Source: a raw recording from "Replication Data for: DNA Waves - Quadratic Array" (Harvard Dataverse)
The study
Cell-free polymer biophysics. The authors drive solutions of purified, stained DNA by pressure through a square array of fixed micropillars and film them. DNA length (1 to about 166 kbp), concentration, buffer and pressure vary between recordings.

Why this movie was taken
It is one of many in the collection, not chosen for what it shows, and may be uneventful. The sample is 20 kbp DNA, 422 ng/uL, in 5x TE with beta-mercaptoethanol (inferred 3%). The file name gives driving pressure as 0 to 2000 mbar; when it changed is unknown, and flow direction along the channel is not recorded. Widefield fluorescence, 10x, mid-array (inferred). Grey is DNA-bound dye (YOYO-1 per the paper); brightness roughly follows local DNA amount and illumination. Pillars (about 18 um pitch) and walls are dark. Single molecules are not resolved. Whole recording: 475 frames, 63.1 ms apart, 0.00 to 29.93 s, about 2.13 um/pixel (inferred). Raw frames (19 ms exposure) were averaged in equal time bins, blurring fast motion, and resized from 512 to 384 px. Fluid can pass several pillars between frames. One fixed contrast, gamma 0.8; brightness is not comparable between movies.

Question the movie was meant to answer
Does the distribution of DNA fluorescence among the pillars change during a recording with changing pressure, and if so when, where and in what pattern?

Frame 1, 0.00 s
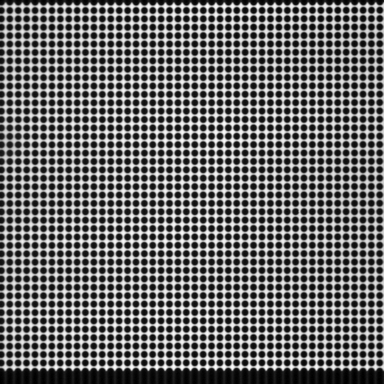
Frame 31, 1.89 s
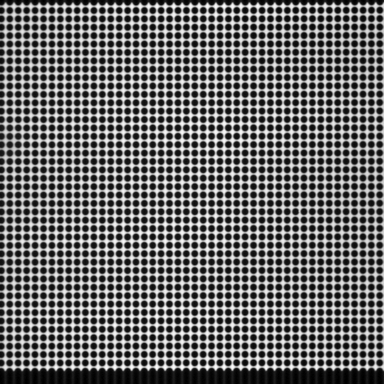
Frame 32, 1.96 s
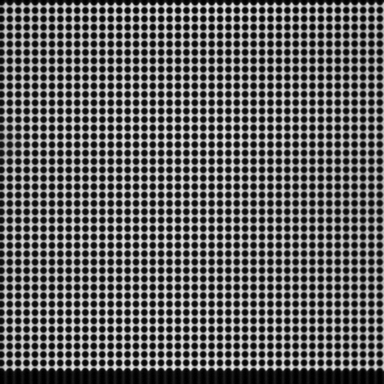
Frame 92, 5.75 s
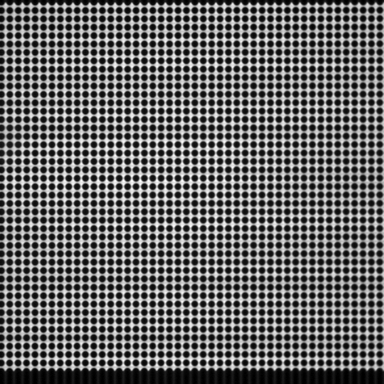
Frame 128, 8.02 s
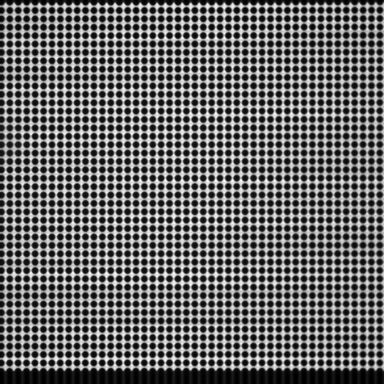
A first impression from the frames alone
Anisotropic dimming at flow start fits flow alignment of DNA read out through dye orientation. Seen (notes' measurements): at 1.96 s YOYO-1 signal falls about 10% overall, about 20% in the flow-carrying necks but only about 8% in sheltered gaps. Established: intercalated dye dipoles lie roughly perpendicular to the helix axis. Inference: for unpolarised light along the optical axis and low-aperture detection, random DNA aligned fully in the image plane should lose about 25% of absorption, or about 30% if the same dipole also sets collection (fixed-dipole geometry, my calculation). Losses of 8 to 20% therefore fit partial alignment without any DNA leaving. The alternatives fit less well. Pressure inflating the channel should brighten it. Isotropic defocus should treat the two kinds of neck alike. Pillars bending downstream should mainly cover the sheltered gaps. True depletion of DNA in the necks remains possible. If alignment is the cause, ordinary unpolarised movies in this dataset contain a map of chain orientation, and much of what is read as concentration may be orientation.

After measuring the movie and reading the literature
DNA glow dims unevenly when flow starts
In both recordings that catch the moment pressure pushes a dense stained-DNA solution through a forest of tiny pillars, the glow drops at once by 6-8% everywhere and more in the channels carrying the flow; DNA strands lining up with the flow would explain the drop, but the polarised-light test that could prove it was not possible here.

The test that would settle this, polarised emission at flow start, could not be run, and neither could an inert-dye or short-DNA control. What follows supports alignment as the likeliest cause but does not demonstrate it.

A dense solution of stained 20 kbp DNA rests among pillars. In 2 of 2 recordings that include a flow start, its glow drops abruptly and recovers as flow dies away. The first reader's figures, 10% overall, 20% in necks and 8% in gaps, match display values in frame 32. Three corrections shrink them. A dim frame in the sister movie reveals subtracted black level; corrected, frame 32 loses 8% overall, 17% in necks and 6% in gaps. One bin later neck and gap are about equally dim, in both movies. And the bright lane widens by 7-9% at the neck, so its centre exaggerates the loss: integrated pillar to pillar, necks lose 12% and gaps 7-8% in both movies. The contrast then holds in 10 of 10 blocks per movie.

What survives is a field-wide, synchronous loss not repaid elsewhere. Haze over the wall falls about 5% too. When the 1500 mbar drop is half done, every part of the field has lost the same 3.2-3.3%, so no depleted front sweeps through. Fluid moves fast enough to flush the field, so synchrony, not slowness, argues against lost DNA. A lamp change would treat all places alike; blur would conserve light. The neck/gap ratio is the same at all four pressures (0.892-0.898) and higher at rest (0.943-0.946). I give alignment 0.55 for the overall loss.

It earns only 0.35 for the neck-gap contrast. A blur acting mainly across the lane nearly gives the neck value, though not gap or junction. Lane-side edges, where shear should be greatest, do not dim. Late in the movie gaps darken as flow weakens, and the lane ends brighter than it began. Alignment predicts none of these. Soft pillars deforming, or DNA shifting sideways or in depth, remain open.

Frame binning could distort the one-bin alternation but not create the lasting loss; resizing limits how well widening and dimming can be separated.

The nearest paper opened, PMC10893274, from the same group, reports polarised emission rising with flow in such arrays. The source paper was not readable. What may be left as new is modest: the size and timing of an unpolarised drop at flow start, and a caution that part of the apparent concentration may be orientation. At onset in the polarisation-split recordings, the summed channels should fall while the cross-flow channel gains share.

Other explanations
LAMP OR EXPOSURE CHANGE. For: abrupt, field-wide. Against: the dim frame scales neck, gap and junction alike (0.62-0.64) whereas flow onset does not; both movies show it. 0.03.

DEFOCUS, VIBRATION OR PRESSURISED PILLARS. For: lane profile broadens 7-9%, edges brighten, an anisotropic blur nearly reproduces the neck; PDMS pillars could thin (inference). Against: pillar interior and wall haze dim rather than fill in; blur conserves the 6-8% that is lost; isotropic blur predicts equal neck and gap (0.914, 0.915). About 0.4 as main cause of the neck-gap contrast; 0.1 for the total loss.

TRUE LOSS OR DEPLETION OF DNA. For: waves move roughly 2.3 and 5.3 mm/s at 500 and 1000 mbar (waves, not fluid), so the field can be flushed in a few bins; related papers describe depletion. Against: no front in 2 of 2 movies; incoming fluid is the same sample; diffusion in 60 ms is negligible (inference). Synchronous cross-stream or depth-wise demixing is not excluded. 0.2 for the onset; likelier for the late gap dimming.

DYE PHOTOPHYSICS OR BLEACHING. Resting decline is only 0.1% in 1.9 s; fresh fluid would brighten. Final brightness above start may be renewal of bleached DNA (inference). 0.07.

CHANNEL INFLATION. Wrong sign as sole cause; could mask part of the loss. 0.05 for anything else.

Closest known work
NEAREST OPENED: PMC10893274 (passages read). Same: group, quadratic pillar array, YOYO-1, 5x TE, about 400 ug/mL DNA; polarised emission near 0 at low flow, larger at high flow; Fig. 8 caption gives polarisation directions perpendicular to the DNA; dark low-DNA regions in gaps in the flow direction. Differs: lambda DNA, steady flow, 100x split polarisation; in passages read, intensity is taken as concentration and no onset drop is described. Left as possibly new: the size, synchrony and within-cell pattern of an unpolarised drop at flow start.

PMC10603618 (passages read): same group, triangular pillars; equates intensity with local DNA concentration.

PMC9611613 (passages read): same group, DNA sorting; polarisation microscopy and a 10x NA 0.45 objective in Methods; no onset result in passages read.

PMC10671323 (not opened, abstract): linear dichroism of flow-aligned DNA; same principle, polarised bulk measurement.

PMC7881160 (not opened, abstract): fluorescence-detected linear dichroism in cells.

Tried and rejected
First pass on the 1500 mbar movie mistook its dim frame for onset; redone in checks. A dim-frame fit on the wrong frame was redone. Display drops of 21-26% in pillar and wall mostly reflect subtracted black level and are not used. Isotropic blur plus shift failed; anisotropic blur fits only in part. A tilt along x exists (main neck 0.82 left to 0.79 right in frame 32), but it is small, is the reverse in the whole-array mean (0.917 to 0.922), and is not a front. Neck/gap ratio of the first table was uncorrected for black level; corrected in a check. Searches for unpolarised dimming on flow alignment found no direct precedent, in open papers only.

Could processing produce it? Averaging raw frames into 63 ms bins smears the step and may distort the one-bin alternation, but cannot make a loss lasting over 10 s. Resizing 512 to 384 px mixes neck with pillar edge (the neck is about 2 px wide) but is constant in time; it limits how well lane broadening and true dimming are separated. Black-level subtraction inflated the losses and was corrected. Gamma is taken from the description. Depth is projected in widefield, so redistribution in depth is not resolved. The excerpts at 500 and 1000 mbar lack an onset.

